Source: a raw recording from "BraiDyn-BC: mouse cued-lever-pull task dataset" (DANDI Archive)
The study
Water-restricted, head-fixed mice were imaged across the dorsal cortex over 15 sessions while learning to pull a lever with the right forelimb within 1 s of a tone and hold it for water. The collection was made to relate cortex-wide activity to movement and to behavioural change during learning.

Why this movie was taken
It is one excerpt of many, not chosen for content. Male VGluT1-Cre::Ai162 mouse VG1-GC#85, 95 days old, awake, training day 4 (40 of 335 trials rewarded). GCaMP6s in excitatory neurons, seen through the intact skull, reports population calcium, not single cells. Left panel: blue-excited fluorescence, fixed contrast. Right panel: blue minus violet dF/F against each pixel's 25th percentile, -6.7% (black) to +23.8% (white); some vessel signal may remain. Olfactory bulbs top, visual cortex bottom, left hemisphere left. 199 frames, 0-59.4 s, 9 raw frames averaged per frame (about 0.3 s), so fast events blur. Scale not recorded. Tones (0.2 s), all scored missed: 3.9, 8.3, 12.7, 17.0, 21.5, 26.4, 30.7, 35.4, 40.0, 44.8, 49.1, 53.8, 58.4 s. Water drops are nevertheless logged at 4.7 and 35.9 s (unexplained). No pulls or licks detected; body movement 0.2-1.0 of session average, highest at 18-20 s.

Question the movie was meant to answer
Does cortical activity change over the minute, where and when, and is any change related to tones, water drops or body movement?

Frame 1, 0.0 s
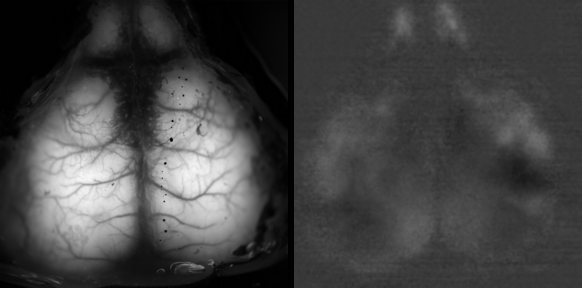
The dorsal cortex of an awake mouse is filmed here through intact skull: both hemispheres, with the olfactory bulbs in front, motor and somatosensory areas behind them, and visual and retrosplenial cortex at the back. Excitatory neurons carry GCaMP6s, which brightens when spiking and synaptic input raise their calcium, so each patch pools thousands of cell bodies, dendrites and axons. Because GCaMP6s decays over hundreds of milliseconds or more, brief bursts appear as smeared rises. Thalamic input, long-range and callosal connections, and arousal-related neuromodulators normally couple these areas, often symmetrically. The recording asks whether tones, unexpected water or body movement shift this activity in a mouse still early in learning that often fails to respond.

Before the first tone, the cortex is in a quiet, uneven state, with most areas near their low reference level. Calcium is modestly raised in both olfactory bulbs, perhaps with sniffing, in a band of right anterolateral cortex, probably sensorimotor, and faintly in its left counterpart and left posteromedial cortex. A right lateral patch just behind that band lies below reference, as, more weakly, does left posterolateral cortex. This could mean less excitatory activity, but imperfectly corrected blood absorption is also possible, especially for so sharp a one-sided dip.

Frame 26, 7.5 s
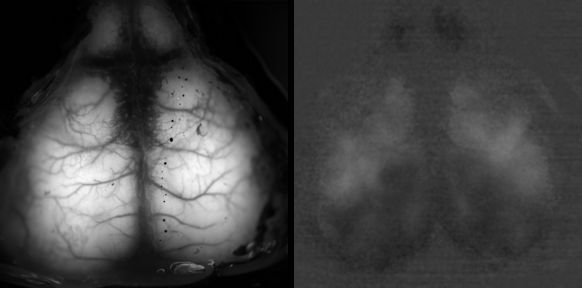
The cortex cycles through large, mostly symmetrical activity patterns that replace one another within about a second, and several come before any tone. At 1.2 s excitatory populations in both anterolateral frontal areas, probably orofacial sensorimotor cortex, rise together; by 1.8 s nearly the whole dorsal cortex has joined them. By 2.4 s anterolateral cortex is below reference while medial frontal and more posterior sensorimotor areas stay modestly raised, and visual cortex leads another broad rise at 3.0 s. Callosal and shared thalamic drive could produce this matching. The undershoot may be reduced firing or delayed blood absorption that was imperfectly subtracted.

By 3.6 s most areas are low. At 5.1 s, after the 3.9 s tone and 4.7 s water drop, medial frontal cortex (probably M2) and lateral somatosensory cortex brighten in both hemispheres, lose nearly all of it by 5.4 s, and anterolateral cortex is well below reference by 6.0 s. Either stimulus could contribute, but with no licks detected and a comparable rise at 1.8-2.1 s, one event cannot establish a link. An oblique frontal-to-lateral band peaks at 7.2 s, again before a tone, and is already weakening at 7.5 s. The "quiet" opening now looks like one phase of this ongoing activity.

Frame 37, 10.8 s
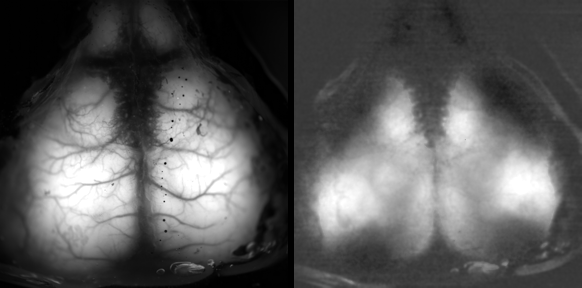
The cortex produces its strongest synchronous event so far. By 10.8 s excitatory populations in medial frontal cortex (probably M2) and lateral somatosensory cortex (probably including barrel cortex) are strongly active in both hemispheres. Midline posterior cortex, probably retrosplenial, joins them, having been below reference at 10.2 s. Raw fluorescence brightens too, supporting a real calcium rise. Anterolateral frontal and posterolateral, probably visual, cortex stay low, so this is a selective network rather than a uniform arousal surge.

The event builds on a weaker frontal-lateral pattern at 10.2 s and resembles the 5.1 s event, suggesting a recurring motif. Reciprocal M2-somatosensory connections and callosal or shared thalamic drive could recruit it; unmeasured whisking is another possible source.

It comes about 2.5 s after the 8.3 s tone, late for a direct sensory response, with no water drop nearby. Frontal-lateral activity was already raised at 8.1 s, and the modest, widespread rise at 8.7 s could be tone-related or ongoing.

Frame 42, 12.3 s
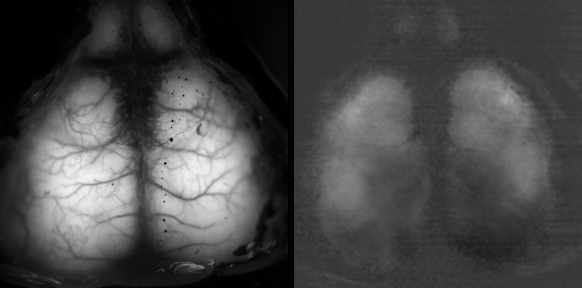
The somatosensory-M2 event peaks at 11.1 s, just after the last note, then wanes as anterolateral frontal cortex becomes active. Lateral somatosensory populations in both hemispheres reach the top of the scale and M2 stays strong; by 11.7 s both have lost more than half their signal but remain raised, while retrosplenial cortex loses most of its own. GCaMP6s clears slowly, so firing probably fell sharply; delayed blood absorption could steepen the fall.

Anterolateral frontal cortex, below reference at 10.8 s, recovers as the event wanes. By 11.7-12.0 s it is as active as M2 and lateral cortex on both sides, and by 12.3 s it is the most active of the three. The olfactory bulbs are modestly raised by 12.0 s. The remaining right lateral activity also lies further forward, perhaps toward face or mouth somatosensory cortex, while right posterolateral, probably visual, cortex dips. This handover partly resembles the opposition seen at 2.4 s, but the networks overlap for about half a second, so they are not strictly exclusive. Sniffing or orofacial movement, which was not measured, could contribute. The shift precedes the 12.7 s tone, so that tone cannot have caused it.

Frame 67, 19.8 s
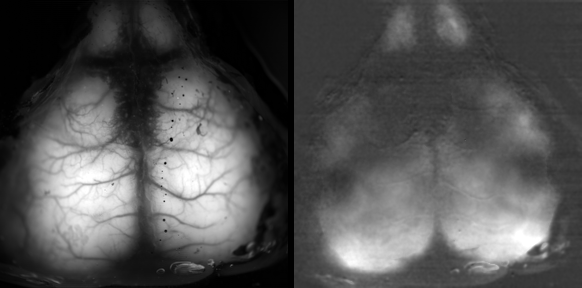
The cortex moves from its frontal-lateral patterns into a strong posterior state during the session excerpt's most active body movement. Excitatory populations in M2 and lateral somatosensory cortex repeat the recurring motif at 15.0-15.6 s, lose it by 15.9 s and repeat it more weakly at 16.2-16.5 s. Anterolateral cortex is already falling at 16.5 s and is far below reference in the frame beginning at 16.8 s, so this low starts before the 17.0 s tone. M2 and lateral somatosensory cortex then sink too, lowest at 17.7-18.0 s, while central areas, probably limb and trunk sensorimotor cortex, are briefly raised at 17.4 s.

Anterolateral cortex rebounds on both sides at 18.6 s, M2 and lateral areas join at 18.9 s, and nearly all cortex is active at 19.5 s. By 19.8 s activity dominates visual, posterior parietal and retrosplenial cortex, with raised olfactory bulbs, while M2 and lateral somatosensory signals have dropped.

In another wide-field study, running correlated weakly positively with primary visual cortex and negatively with barrel cortex (PMC5883328), a similar contrast. Arousal or movement is therefore a plausible cause; the tone might help trigger the later sequence, but one pairing cannot show it. The brain shifts slightly at 19.8 s, so vessel edges and margins may be exaggerated. The broad frontal-lateral rise at 14.7 s weakens my idea of two simply alternating networks.

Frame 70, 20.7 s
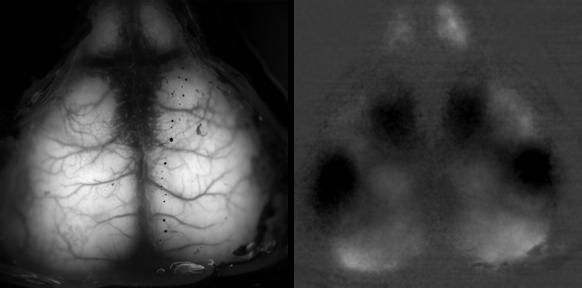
The movement-associated posterior state winds down, and the M2-lateral somatosensory network drops well below reference. Visual cortex is still strong on both sides at 20.1 s, then declines over the next 0.6 s but remains raised. Parietal activity shrinks to faint central patches and retrosplenial cortex returns near reference. The brain shift and vessel edges subside by 20.4 s while visual activity persists, so displacement alone does not explain the posterior signal.

M2 and lateral somatosensory cortex darken together in both hemispheres, the lateral areas reaching the bottom of the scale by 20.7 s. These resemble the areas recruited together at 11.1 and 15.0-15.6 s, suggesting that they also fall silent together, perhaps through shared loss of excitatory drive or local inhibition. Delayed blood absorption could deepen the dips.

Right anterolateral cortex and the right olfactory bulb stay raised. The decline began between 19.2 and 19.8 s, inside the movement peak, so movement or arousal itself could have suppressed these areas, as running does in barrel cortex elsewhere (PMC5883328); the 21.5 s tone comes too late.

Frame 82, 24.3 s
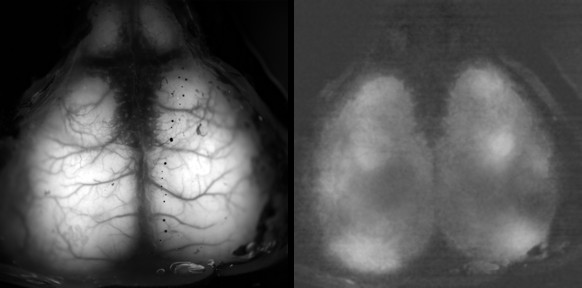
The cortex rebounds from its frontal-lateral dip and passes through two widespread rises, the second without a nearby tone. By 21.3 s M2 and lateral somatosensory cortex have left their lows and a bilateral anterolateral band is active. That speed argues against slow blood-volume change as the dips' main cause. This frame's averaging window may just touch the 21.5 s tone, but the rebound is probably spontaneous.

At 21.9 s nearly all dorsal cortex is modestly raised, as at 8.7 s, each about 0.4 s after a tone. However, a stronger rise at 24.3 s comes 2.8 s after the last tone, so a tone is not required. Shared thalamic drive or neuromodulation could cause both.

In between, activity retreats to anterolateral cortex while posterior areas fall. Left lateral somatosensory cortex dips largely alone at 23.1 s, so this network does not always fall silent together. At 24.3 s visual cortex and paired central foci, probably limb sensorimotor cortex, stand out, while the olfactory bulbs are near reference.

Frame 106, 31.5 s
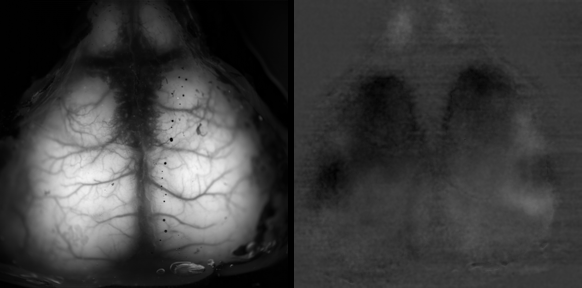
The cortex passes from a posterior-weighted state through a strong M2-lateral event to a frontal-lateral state, then frontal cortex falls silent. At 25.5 s lateral somatosensory and posterior populations are raised while anterolateral frontal cortex and the olfactory bulbs dip. M2 and both lateral somatosensory areas then surge at 25.8-26.4 s, the right lateral area strongest, and visual cortex takes over as the strongest area by 26.7 s. Mean cortical activity was already as high before the 26.4 s tone as after it and falls by 27.0 s, so no tone response is visible. It also shows that visual cortex can activate outside the 18-20 s movement peak.

By 27.6 s M2 and left lateral cortex are slightly below reference. By 27.9 s visual and retrosplenial signals collapse while frontal and lateral areas and the bulbs are raised. M2-lateral activity returns from 29.4 s and peaks at 30.6 s, with M2 near its 11.1 s strength; this frame includes the 30.7 s tone, but the event was well under way.

At 31.5 s, 0.8 s after that tone, both frontal cortices and left lateral somatosensory cortex are below reference, probably from lost excitatory drive or inhibition, in an interval of raised body movement. Right posterolateral cortex and the left bulb stay raised, so bulb and frontal activity are not strictly coupled.

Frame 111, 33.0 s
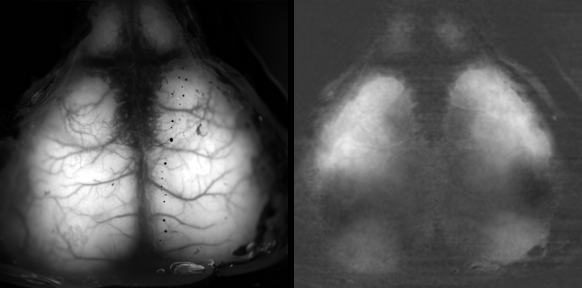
The frontal network rebounds from a deep low into the strongest anterolateral event so far. At 31.8 s M2 and both lateral somatosensory areas are far below reference, nearly as low as at 20.7 s, so the one-sided dip has become bilateral. Anterolateral cortex, probably orofacial motor and mouth somatosensory areas, recovers first at 32.1 s while the lateral areas stay low. It is clearly raised on both sides by 32.4 s and reaches about 16% above reference by 33.0 s. So large and symmetrical a climb suggests shared thalamic drive or callosal recruitment, perhaps released by the preceding silence.

Right lateral somatosensory cortex remains low at 33.0 s, and medial frontal cortex is weaker than its anterolateral neighbour, so this is not the M2-lateral motif. Visual cortex, low at 32.4 s, rises on both sides by 33.0 s, another mixed state.

The event builds 1.4-2.3 s after the 30.7 s tone, late for a direct sensory response, with no nearby water or licks. Body movement drops from 0.7 in 30-32 s, when the low developed, to 0.2 in 32-34 s, so the rise belongs to stillness; unmeasured face movement remains possible. The bulbs were raised beforehand and do not grow with the frontal rise.

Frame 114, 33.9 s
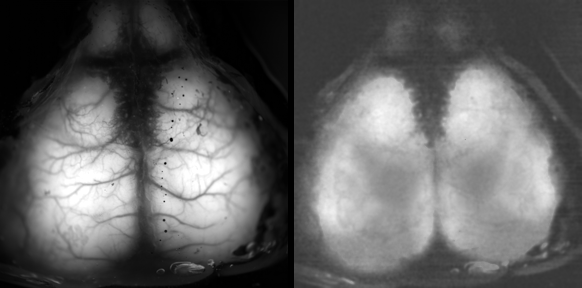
The anterolateral event grows into the most widespread strong activation so far, recruiting nearly the whole dorsal cortex. Excitatory activity first extends backward along the lateral edge and into medial frontal cortex, reaching lateral somatosensory areas by 33.6 s as retrosplenial cortex starts to rise. The brief visual rise weakens at 33.3 s and is gone by 33.6 s, when the left side is slightly below reference. By 33.9 s visual, retrosplenial and parietal areas are all raised, while M2 and lateral somatosensory cortex are strongest and central, probably limb and trunk, sensorimotor areas are among the weakest.

The early front-to-back order fits spread through corticocortical connections, but the near-simultaneous posterior jump within one frame suggests added shared drive, perhaps thalamic or neuromodulatory. That speed argues against blood volume, and the weakly changed bulbs argue against a general illumination shift.

The event comes 3.2 s after the last tone, before the next tone and water drop, and in an interval with body movement at its lowest (0.2). It strengthens the case that broad rises need neither a tone nor body movement.

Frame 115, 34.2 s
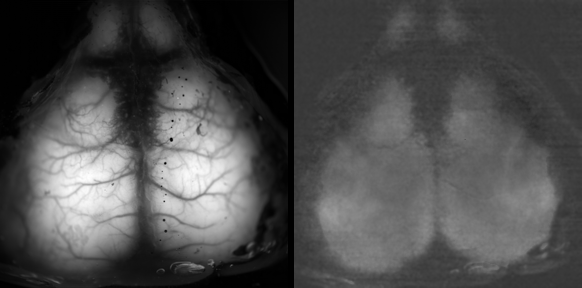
The cortex-wide activation ends almost everywhere at once, returning most of the dorsal cortex to a weak, posterior-weighted state within one 0.3 s frame. Anterolateral frontal cortex, which led the event, falls furthest, to slightly below reference along its outer edge. M2 loses most of its signal but stays modestly raised. Posterolateral, probably visual and neighbouring lateral somatosensory, areas hold the most activity on both sides, and central sensorimotor cortex no longer stands out as a weak zone.

So near-simultaneous a stop suggests that a shared drive was withdrawn or that local inhibition spread across areas; the front may lead because it fired first. The fall is steep for slow-clearing GCaMP6s, so firing was probably brief, and imperfect blood correction may add to it. The bulbs stay mildly raised, again arguing against an illumination shift.

The collapse precedes the 35.4 s tone and 35.9 s water drop, so neither can explain the event's end.

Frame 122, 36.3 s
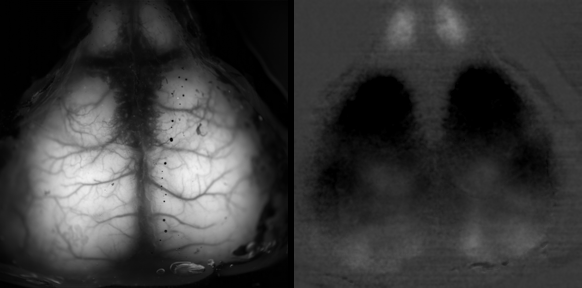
The frontal cortex swings twice into silence: first anterolaterally, then across the whole frontal cortex soon after a tone and a water drop. The collapse was unfinished at 34.2 s: by 34.5 s both anterolateral areas reach the bottom of the scale while M2 is only slightly below reference. They are back just above reference by 34.8 s while lateral somatosensory cortex dips, a rebound order like that at 32.1 s.

Visual cortex is already rising at 35.1 s, and by 35.4 s most areas are active, visual cortex most of all, so this rise began before the tone. By 35.7 s frontal signal has faded while paired oblique central bands, probably limb sensorimotor cortex, strengthen. M2 and anterolateral cortex then reach the bottom of the scale by 36.3 s, with lateral somatosensory cortex also low and visual foci and bulbs still raised.

M2 also dipped about 1 s after the 17.0 and 30.7 s tones, perhaps through tone-evoked inhibition, although the 34.5 s anterolateral dip needed no tone. Body movement is raised in 34-36 s, as it was in 30-32 s, so a small movement after the tone could link the two. Frontal fading began before the 35.9 s water, and M2 brightened after the 4.7 s drop, so water has no consistent effect.

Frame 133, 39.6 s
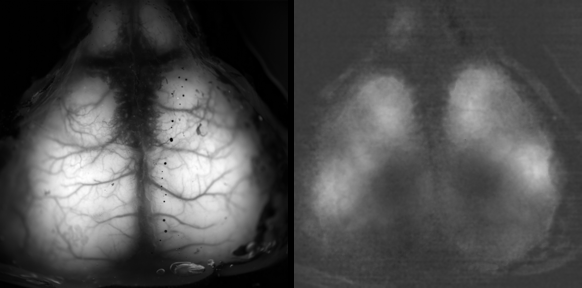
The cortex rebounds from its frontal silence and ends in another strong frontal-lateral event before the next tone. By 36.9 s excitatory populations across frontal and sensorimotor cortex are modestly raised, a recovery within 0.6 s that again favours restored excitatory drive over slow blood-volume change. By 37.5 s activity narrows to M2 and lateral somatosensory cortex while anterolateral cortex dips, a weak repeat of the recurring motif. It largely fades by 37.8 s, then returns at 38.1 s while visual cortex is well below reference on both sides.

At 38.7 s both lateral somatosensory areas rise about equally. The left falls back at 39.0 s while the right stays active, and by 39.6 s both are strong and M2 has joined; paired central areas, probably limb and trunk sensorimotor or parietal cortex, stay low. This brief imbalance is not a right-sided start, so shared input to both hemispheres, with momentary local differences, explains it more simply than spread from right to left. The bulbs fade meanwhile, so they do not follow this event.

The event comes 4.2 s after the last tone and 3.7 s after the water drop, so it is probably spontaneous or linked to unmeasured whisking.

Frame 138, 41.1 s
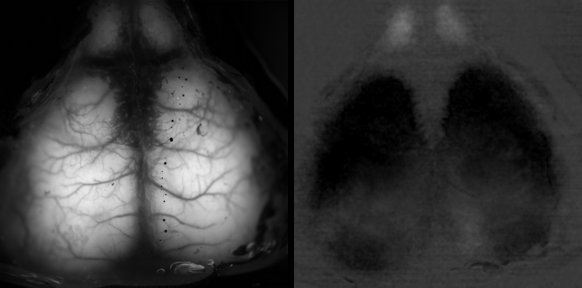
The cortex completes another M2-lateral somatosensory event, then plunges into frontal and lateral silence across both hemispheres. At 39.9 s both networks are near their peak and retrosplenial cortex joins, as at 10.8 s, while paired central areas stay low; at 40.2 s M2 and lateral cortex are still at full strength as activity spreads into retrosplenial, posterior and central cortex, the second most widespread strong activation so far after 33.9 s. The event was already strong before the 40.0 s tone, which could at most have added to this late broadening.

Anterolateral cortex fades first, at 40.5 s, while lateral and posterior activity lingers. By 41.1 s frontal and lateral excitatory populations reach the bottom of the scale, and raw fluorescence dims too. Visual areas are also low, except for a weak right medial posterior patch.

This is another frontal dip about 1 s after a tone in an interval of raised body movement, but like the 34.5 s dip it follows a strong widespread event, so inhibition or lost drive after that activation may explain it without sound. Delayed blood absorption could deepen it. The olfactory bulbs brighten meanwhile, perhaps with sniffing, arguing against a general illumination drop.

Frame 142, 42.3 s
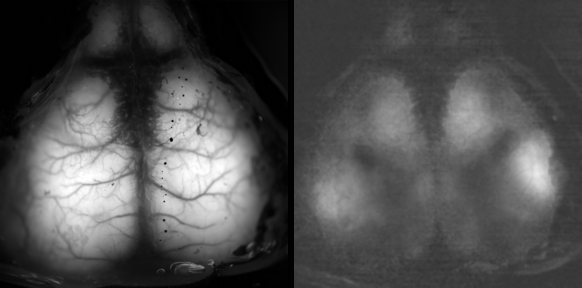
The cortex climbs out of its deep silence in steps and rebuilds the M2-lateral somatosensory motif within 1.2 s. By 41.4 s anterolateral cortex is back near reference, while medial frontal and central areas stay low and visual cortex dips further. By 41.7 s visual and retrosplenial areas are modestly raised. Broad frontal activity follows at 42.0 s, then concentrates in M2 and both lateral somatosensory areas by 42.3 s. This anterolateral-first recovery resembles 32.1 s.

The right lateral area is stronger at 42.3 s, about 17% against 10% above reference, and a faint right patch is visible at 41.7 s, so the two sides may receive unequal input here, perhaps from unmeasured whisker or face movement. Its focus lies further forward than the left one, but it did so at 15.0 and 30.6 s too, so head alignment or anatomy may explain that offset.

Paired foci between M2 and lateral cortex, probably limb sensorimotor, recover last, which suggests local inhibition or missing drive. The event comes 2.3 s after the tone with no water nearby, so neither is a likely direct trigger. The bulbs fade meanwhile.

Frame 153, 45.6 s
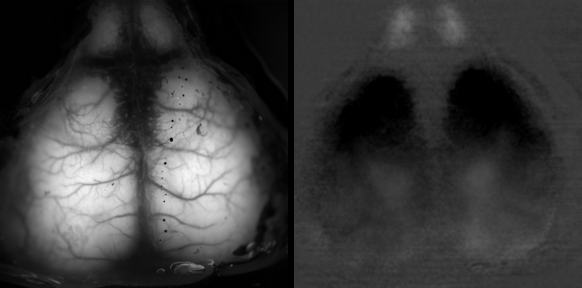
The frontal cortex again falls into deep silence soon after a tone, ending a run of fast state changes. By 42.9 s the M2-lateral motif has collapsed, with oblique bands of probable limb and face sensorimotor cortex below reference and left visual cortex raised. At 43.5 s nearly all dorsal cortex activates, 3.5 s after the last tone, so shared thalamic or neuromodulatory drive is a likelier source than sound. By 43.8 s only visual cortex stays strong, while the bulbs brighten, perhaps with sniffing, and at 44.1 s M2 and left lateral cortex are well below reference with no recent tone.

At 44.7-45.0 s, around the 44.8 s tone, activity rises modestly, most in both lateral somatosensory areas. By 45.6 s M2 and anterolateral cortex reach the bottom of the scale, while faint paired central foci persist. Four consecutive tones have now been followed by such dips within about 1.1 s, each in an interval of raised body movement or just after one, so a small movement after the tone could be involved. This dip follows only a modest rise, which weakens post-activation silence as a sufficient explanation, but the tone-free lows at 34.5 and 44.1 s prevent a firm link to sound.

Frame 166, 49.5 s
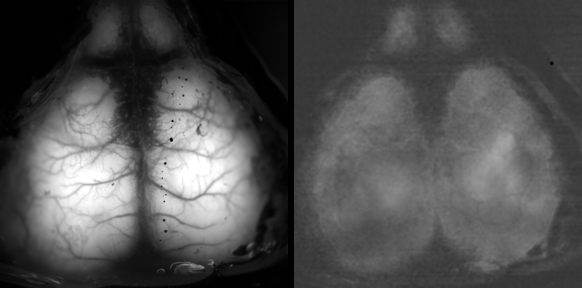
The cortex recovers from its frontal silence region by region, then activates broadly just after a tone. By 46.2 s the low has spread along both lateral somatosensory cortices. Anterolateral cortex and paired central foci, probably limb sensorimotor, lead the recovery at 46.5 s; the left focus is strongest by 46.8 s, while medial frontal cortex lags. These foci recovered last at 42.3 s, so the order is not fixed and probably depends on which inputs return first. The left focus lies opposite the trained forelimb, but no pull was detected.

Right lateral somatosensory cortex dominates at 47.4 s. By 48.0 s visual, medial frontal and most other cortex is below reference, and bilateral frontal-lateral activity follows at 48.3 s, with a small left visual focus. At 48.9 s lateral and parietal areas are low while the bulbs stay raised; this low starts too early for the 49.1 s tone to explain it.

By 49.5 s nearly all areas are raised, central and right limb areas most, and raw fluorescence brightens. Cortex was still low in the frame just after the tone, so this is the clearest jump yet to follow one. The 0.4 s delay matches 8.7 and 21.9 s, strengthening a possible tone-evoked or alerting response, although similar rises occurred without tones.

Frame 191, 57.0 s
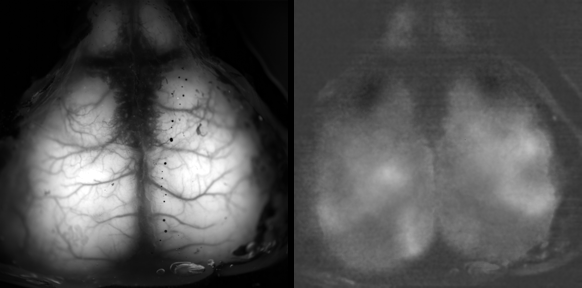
The cortex first splits front from back after the 49.1 s tone, then keeps exchanging regional patterns. By 49.8 s paired central foci, probably limb, trunk or parietal cortex, reach about 15% above reference, with visual and retrosplenial areas active too. At 50.1-50.4 s M2 and anterolateral cortex are deeply silent while these central foci stay strong. This is the fifth consecutive tone followed by a frontal low, again with body movement raised. At 50.7 s anterolateral and medial visual areas are raised while M2 is still low.

M2, anterolateral and lateral somatosensory populations then activate strongly on both sides at 52.5-52.8 and 53.4 s, before the 53.8 s tone and with no water nearby, probably through shared thalamic or callosal drive. At 54.3-54.9 s activity is broad, strongest in visual foci by 54.6 s. M2 stays raised until 55.2 s, so this tone, given with little movement, breaks the run of frontal dips.

By 55.8 s visual and central areas are below reference while both lateral somatosensory areas remain active, suggesting regionally selective inhibition or lost drive. A strong, nearly cortex-wide M2-lateral event follows at 56.4 s, 2.6 s after the tone and probably spontaneous. By 57.0 s it is fading, anterolateral cortex is dipping locally, and left central, medial visual and right lateral foci remain.

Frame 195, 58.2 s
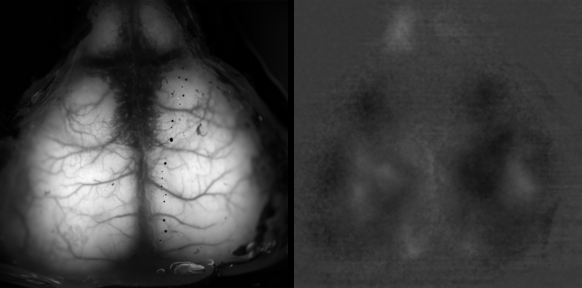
The cortex lets the 56.4 s M2-lateral event decay, then loses nearly all of it just before or as the last tone starts. At 57.3 s excitatory populations in M2 and right lateral somatosensory cortex stay active while anterolateral cortex dips locally and visual activity falls. The left lateral area strengthens slightly at 57.6 s, as both visual cortices drop below reference. The right dominance here comes late: the left lateral area was at least as strong at 56.4-56.7 s, so the two sides decay unevenly and the right does not lead the left.

By 57.9 s lateral activity fades while anterolateral cortex rises, the handover seen at 11.7-12.3 s. By 58.2 s frontal, left lateral and right central areas, probably limb sensorimotor, are low, leaving weak right lateral, left central and medial visual foci. The left bulb remains raised.

This averaging window touches the 58.4 s tone, but the decline began earlier, so withdrawn drive or local inhibition is likelier. Like 34.5 s, it shows that frontal activity can fall without a preceding tone.

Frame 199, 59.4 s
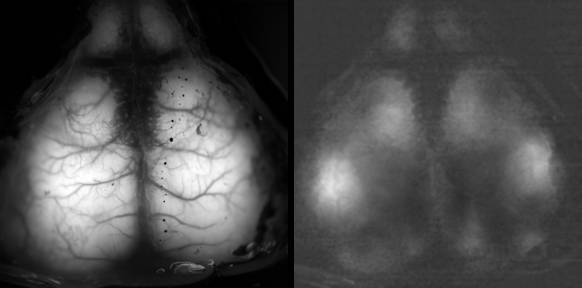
The cortex leaves its low and rebuilds the M2-lateral somatosensory motif in the second after the last tone. By 58.5 s excitatory populations in both anterolateral frontal areas rise first, as in the recoveries at 32.1 and 41.4 s. By 58.8 s they strengthen and visual cortex joins modestly, another broad rise about 0.4 s after a tone. Activity then extends backward along the lateral cortex by 59.1 s, and by 59.4 s concentrates in M2 and both lateral somatosensory areas while anterolateral cortex fades and central areas stay low.

This takes nearly a second, too slow for axonal conduction alone, so successive recruitment of local circuits or shifting thalamic drive is likelier. The two lateral areas rise together, and the left ends strongest, so neither hemisphere leads consistently.

The tone may have triggered or timed the rebound, though similar sequences occurred without one. M2 is strongly active from 1.0 s after this tone, with body movement low, so the frontal dip that followed several tones is not an obligatory response.

